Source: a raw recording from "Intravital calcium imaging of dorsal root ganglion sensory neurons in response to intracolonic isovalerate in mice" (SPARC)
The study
The authors image the exposed, intact L6 dorsal root ganglion of isoflurane-anaesthetised NaV1.8-GCaMP6s mice by confocal microscopy, with the spine stabilised, while isovalerate (200 μM) is delivered into the colon by rectal catheter. One group first receives alosetron, a 5-HT3 receptor antagonist, 10 minutes before isovalerate, to test whether serotonin signalling is involved. Males and females were used.

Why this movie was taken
It is one of many recordings, from 38 mice in all, made to follow sensory neuron activity at baseline and after treatment. This mouse is in the alosetron plus isovalerate group. Single grey panel: GCaMP6s in NaV1.8 neurons, brighter when calcium rises. 250 frames, about 1 s apart, 0 to about 253 s; 1.66 µm per pixel (field about 850 µm). Lightly smoothed, gamma 0.7, one contrast for this movie only, so brightness cannot be compared between movies. Movement is not corrected. Which protocol step this file covers, and whether or when an enema is given in it, are not recorded. It was not chosen for its content and may be uneventful.

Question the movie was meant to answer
Does calcium in the ganglion's sensory neurons change during the recording, and if so in which cells and when?

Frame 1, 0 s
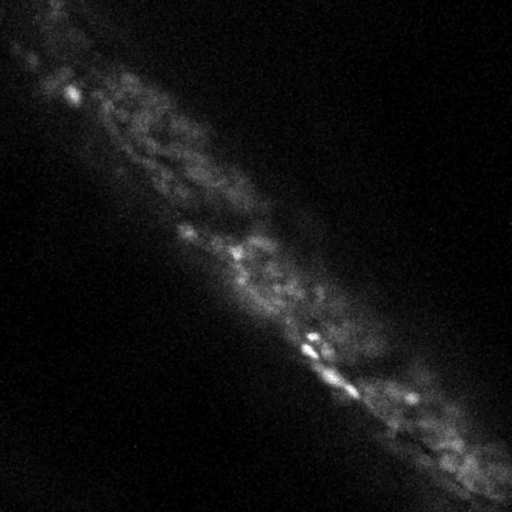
The L6 dorsal root ganglion holds the cell bodies of sensory neurons that each send one axon branch to the periphery and another to the spinal cord. Most NaV1.8 neurons are nociceptors, and only a minority of those at L6 supply the colon. When such a neuron fires, voltage-gated channels admit calcium into its soma, and GCaMP6s brightens within a fraction of a second and fades over a second or more.

From other work, isovalerate excites enterochromaffin cells in the gut lining, whose serotonin opens 5-HT3 channels on nearby nerve endings. Alosetron blocks those channels, so this mouse tests whether colonic drive reaches the ganglion without them.

At this moment most neurons look quiet: packed, rounded somata carry a low, fairly even GCaMP6s signal along a narrow strip of in-focus ganglion. A few stand out, chiefly a cluster and an elongated chain along one margin, plus isolated somata elsewhere. The bright bodies, about 15–30 µm across, fit small-diameter neurons; the drawn-out chain could be adjoining somata or include an axon.

One frame cannot separate firing from high resting calcium, strong reporter expression, or damage from the exposure. Only rises and falls over time will tell.

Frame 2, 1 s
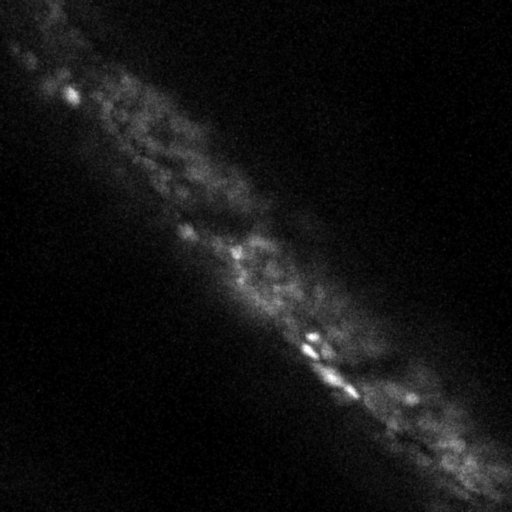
One small neuron between the marginal cluster and mid-ganglion may be coming down from a burst that ended before the recording: its GCaMP6s signal starts above its neighbours and drops by about a third of that excess within this second. In DRG neurons the sensor decays after a single spike with a time constant near 0.7 s (PMC5898788), so a fall of this size suits a neuron that has just fired several times, but two frames alone cannot prove it.

The other neurons show no clear calcium event. The marginal cluster, the chain and the isolated bright somata hold nearly the same signal, and no quiet neighbour lights up. Because a single-spike signal should already have faded noticeably, their steadiness argues against one brief burst caught at the start, and leaves sustained firing, high resting calcium or strong reporter expression.

The dim somata as a group barely change, so no shared calcium fall is under way. The marginal chain shows a clear narrowing between its two bright segments, which makes adjoining elongated cell bodies somewhat more likely than one continuous axon.

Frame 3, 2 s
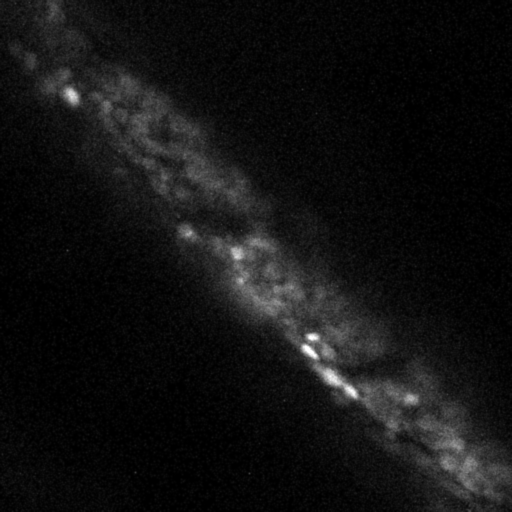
The small neuron between the cluster and mid-ganglion keeps losing GCaMP6s signal, now to about half of its starting excess, while the cells around it hold steady. A fall confined to one soma and continuing in the same direction fits calcium clearing after a burst better than tissue movement, which would carry its neighbours along. A small soma within mid-ganglion also dims a little and may be doing the same.

The marginal cluster, the chain and the bright soma at the far end of the ganglion keep nearly the same signal for two seconds. A brief burst at the start should have faded by now, so these cells more likely have steadily high calcium, from ongoing firing or injury, or simply carry more reporter.

Among the other dim somata, some outlines become crisper while neighbours blur, as expected when breathing or pulse moves the tissue through focus. No neuron is newly recruited, so this stretch says nothing yet about colonic drive or its block by alosetron.

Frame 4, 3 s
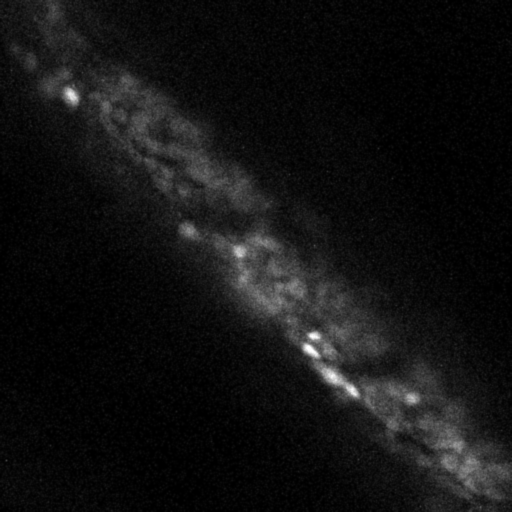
No neuron starts a new calcium rise in this second. The small neuron between the cluster and mid-ganglion stays well below its level at the start, as expected after a burst that ended at or before the first frame. The marginal cluster, the chain and the bright soma at the far end hold their GCaMP6s signal for a third second, which does not separate sustained high calcium from strong reporter expression.

The tissue itself moves: somata in the middle of the ganglion slide about 4–5 µm while the far-end soma moves less than 1 µm over the same second, so the ganglion is flexing, probably with breathing or pulse. The soma at the mid-ganglion margin looks fuller and smoother as a small bright spot in a nearby cell blurs, which fits a change of position and focus. The chain keeps its narrowing between two segments even as its outer segment dims with the movement, so adjoining cell bodies remain the better reading than one axon.

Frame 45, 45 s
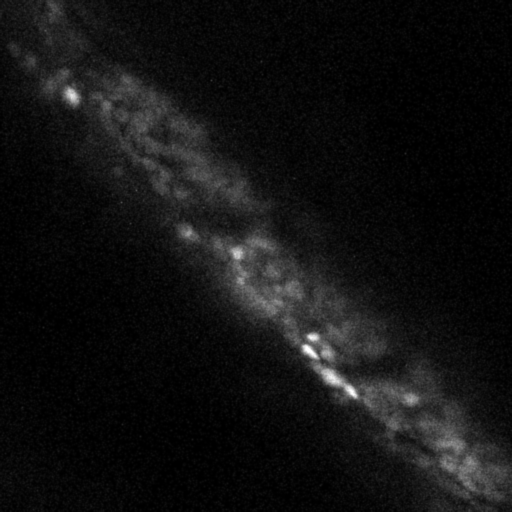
Several small neurons fire during this interval, each on its own schedule. A soma within mid-ganglion brightens by nearly half at about 20 s, stays raised for some 20 s and returns close to its resting level by 45 s, as expected from a sustained spike train. The small soma between the cluster and mid-ganglion, back at rest by about 8 s, gives a second short pulse near 24 s, and a neuron between mid-ganglion and the far end gives a two-second pulse near 27 s. Beyond the marginal chain, one or two adjoining neurons pulse repeatedly, most clearly near 18 s and 37–42 s. Neighbours stay level during these pulses, so calcium entry explains them better than movement through focus.

The marginal cluster, the chain and the far-end soma do not take part. Their steadiness over 42 s favours high resting calcium, injury or heavy reporter expression over irregular firing, although regular tonic firing could also look flat. The dimmer soma against the cluster shows only breath-to-breath flicker and no lasting gain.

Pulses out of step in single cells look like ongoing activity rather than a response to one stimulus. About 5% of DRG neurons fluctuate like this without stimulation in other anaesthetised mice (PMC5898788).

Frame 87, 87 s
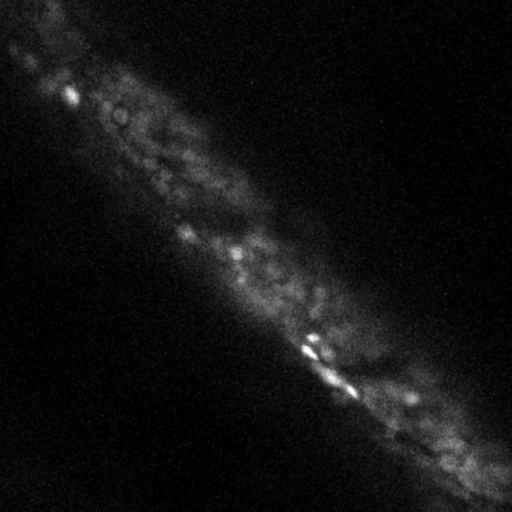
The ganglion's small neurons now fire more conspicuously. A dim soma beside the marginal cluster lights up from about 67 s, more than doubles its GCaMP6s signal by 71 s and is nearly back to rest by 77 s. The climb over 3–4 s and decay over several more are slower than a single-spike signal, so this was probably a spike train. Two neurons in the far half of the ganglion brighten by about half at 71–75 s, overlapping with it although one lies some 350 µm away.

Two small somata between the cluster and mid-ganglion follow. The lower one rises from about 76 s and is still roughly doubled at 87 s; the upper one rises from about 82 s and peaks near 86 s. Near the far-end soma, one neuron brightens in steps from about 81 s as a ring around a dark centre, as expected where GCaMP6s fills the cytoplasm but stays out of the nucleus. That pattern argues against severe damage in this cell, and its stepwise rise suggests repeated firing.

The marginal cluster and chain stay level while these neighbours fire, so a focus shift does not explain the events. Staggered onsets in a few cells show activity but not its source: ongoing firing and a partial colonic response both remain possible.

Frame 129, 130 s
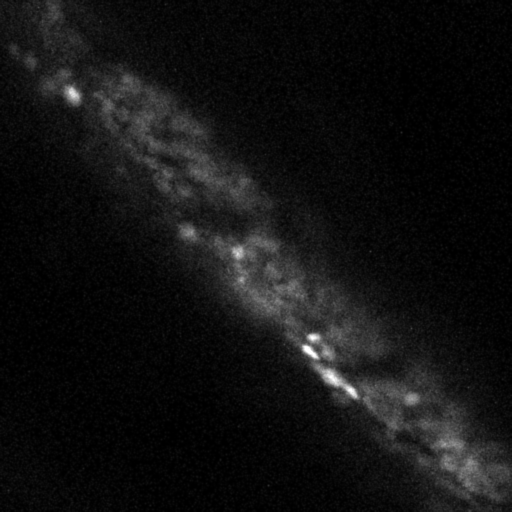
The wave of single-cell activity runs through most of this interval and has largely died down by 130 s. The rimmed neuron near the far-end soma keeps climbing in sawtooth steps to about three-quarters above rest near 100 s, then falls back by about 123 s, which fits some 40 s of repeated bursts. Its nearest neighbours change far less. The upper of the two small somata between the cluster and mid-ganglion is back at rest by the early 90s and the lower by about 102 s, so their fading is calcium decay after firing.

Other neurons take brief turns. The neuron between mid-ganglion and the far end pulses near 88 s, and the soma beside the cluster fires again, more weakly, near 100 s together with one of its partners from 72 s. Near the end of the ganglion beyond the chain, one small cell brightens at 111–117 s, and another nearly doubles within one frame at 119 s and fades over the next four seconds.

The marginal cluster and chain take no part. The far-end soma has drifted slightly brighter without any burst, which could be a slow calcium rise or a slow change of focus. Firing in scattered cells, each with its own duration, argues against one synchronous volley.

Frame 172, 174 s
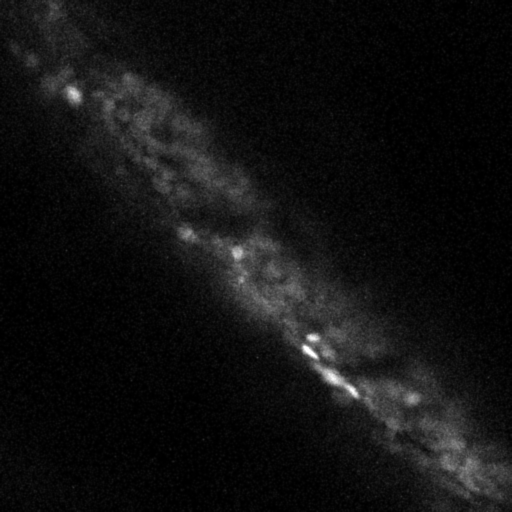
A last run of clear events passes through the ganglion before it quietens. The upper small soma between the cluster and mid-ganglion fires again at about 133–139 s, doubling its GCaMP6s signal, while the lower one stays at rest; two adjacent cells behaving differently is hard to explain by tilting. The dimmer soma tucked against the marginal cluster then brightens by about four-fifths near 140 s and decays over some five seconds, its first clear calcium event, while its bright neighbours hold level. The pulsing cells beyond the chain peak near 148 s, and the neuron between mid-ganglion and the far end repeats its short pulse near 146 s, about a minute after the one at 88 s.

From about 155 s until 174 s no large event is seen. The rimmed neuron near the far-end soma lies at its resting level, its ring faint because the cell is quiet. The marginal cluster and chain remain steady, which fits a stable baseline or heavy reporter expression. The far-end soma looks dimmer at 174 s only because one breath-like movement displaces it by about 4 µm for a single frame.

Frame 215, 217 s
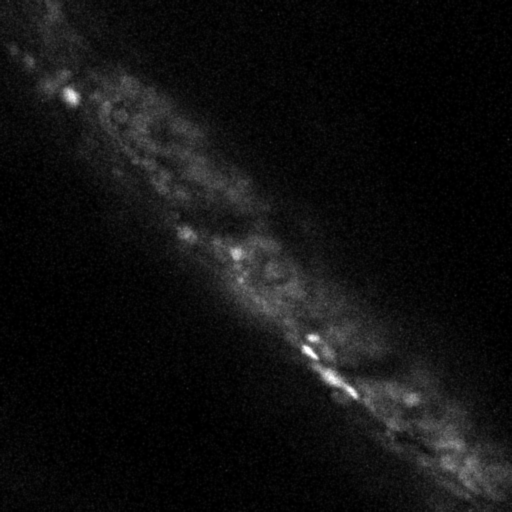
The ganglion is quieter now, with only small calcium events. The rimmed neuron near the far-end soma fires weakly twice, rising about 40% near 182 s and about 25% near 214 s, each time falling back within several seconds. Its clean ring at 217 s therefore comes just after a small pulse. A soma within mid-ganglion shows a low, slow rise near 184–195 s, and the pulsing cells beyond the chain brighten again near 214 s. None matches the large events between about 67 and 150 s.

The marginal cluster, the chain and the brighter mid-ganglion somata stay nearly level, with at most a slight fade that the dim tissue shares, as bleaching or slow defocus would produce. The far-end soma looks brighter than at 174 s, but that moment fell within a single-frame displacement; a second later it was already almost as bright as now, so no new rise is needed in this interval.

The dimmer soma against the cluster shows only the rim-or-filled flicker of movement through focus at its usual mean level.

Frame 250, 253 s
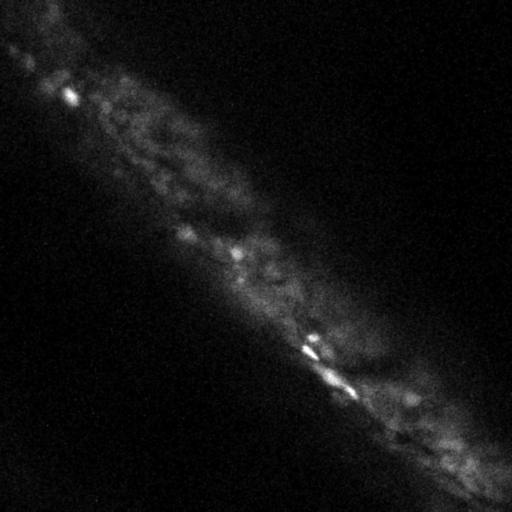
A few neurons are still firing as the recording ends. The neuron between mid-ganglion and the far end gives its fourth short pulse near 245 s, about the same size as those at 27, 87 and 146 s, so it behaves like a cell that bursts occasionally and resets fully. The upper small soma between the cluster and mid-ganglion gives brief pulses near 244 s and 249 s, about 30% and 50% above rest. The larger events seen between about 67 and 150 s do not return.

The marginal cluster, the chain and the mid-ganglion bright somata still show no transient after more than four minutes, so a stable baseline or heavy reporter expression remains likelier than intermittent firing. The far-end soma ends slightly brighter than at 217 s, continuing a slow climb without bursts; a small lasting calcium rise or a slow change of focus could each do this.

Activity in scattered cells, without a known enema time, could be ongoing firing, colonic drive that escapes alosetron, or input from other tissues served by L6.

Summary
NaV1.8 neurons, mostly nociceptors, take in calcium when their somata spike, so GCaMP6s reports firing. In this ganglion at least a dozen small neurons show calcium transients, mostly out of step. One is already decaying at 0 s. A few short pulses and one 20 s rise follow before 45 s. Activity is densest from about 67 to 150 s: a soma beside the marginal cluster more than doubles at 71 s, a pair between the cluster and mid-ganglion doubles around 86 s, the rimmed neuron near the far-end soma fires in steps from 81 to 122 s, a cell beyond the chain nearly doubles at 119 s, and the dimmer soma against the cluster fires at 140 s. Only small or brief events follow.

The brightest cells do the least. The marginal cluster and chain show no transient and at most a slight fade. The far-end soma climbs by about a fifth to a quarter, mostly in the first 100–125 s, with no burst; its brief dips are movement of a few micrometres, probably with breathing.

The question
Yes: calcium changes in individual sensory neurons, at times spread over the recording. Rises confined to one soma, with fast onset, decay over seconds and level neighbours, are not explained by movement. What drives them is not shown. About 5% of DRG neurons fluctuate without stimulation in other anaesthetised mice (PMC5898788), and another recording from this mouse also contains scattered transients. Colonic isovalerate activates about 6.5% of neurons in males, and alosetron attenuates this (PMC13257258). Without the enema time or the identity of colonic neurons, ongoing firing, residual colonic drive and input from other tissues cannot be separated, and no effect of alosetron can be judged.

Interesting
1. Three well-separated neurons brighten together at about 71–75 s, and two of them again near 100 s. This could be shared peripheral input or chance among many active cells. Low confidence; test with longer recordings, retrograde colonic labelling and a timed enema.

2. One neuron between mid-ganglion and the far end gives four similar pulses at about 27, 87, 146 and 245 s. The first three are about a minute apart, which could reflect a slow colonic contraction or intrinsic bursting. The pulses are fairly certain, the cause is not; test by recording colonic pressure alongside and blocking nerve conduction with lidocaine.

3. The marginal cluster and chain stay bright while neighbours fire. They could be strong expressers, neurons with high resting calcium from surgical injury, or autofluorescent non-neuronal cells near the capsule. Test with a reporter-negative mouse, ATF3 and macrophage staining, and a closing capsaicin or potassium challenge.

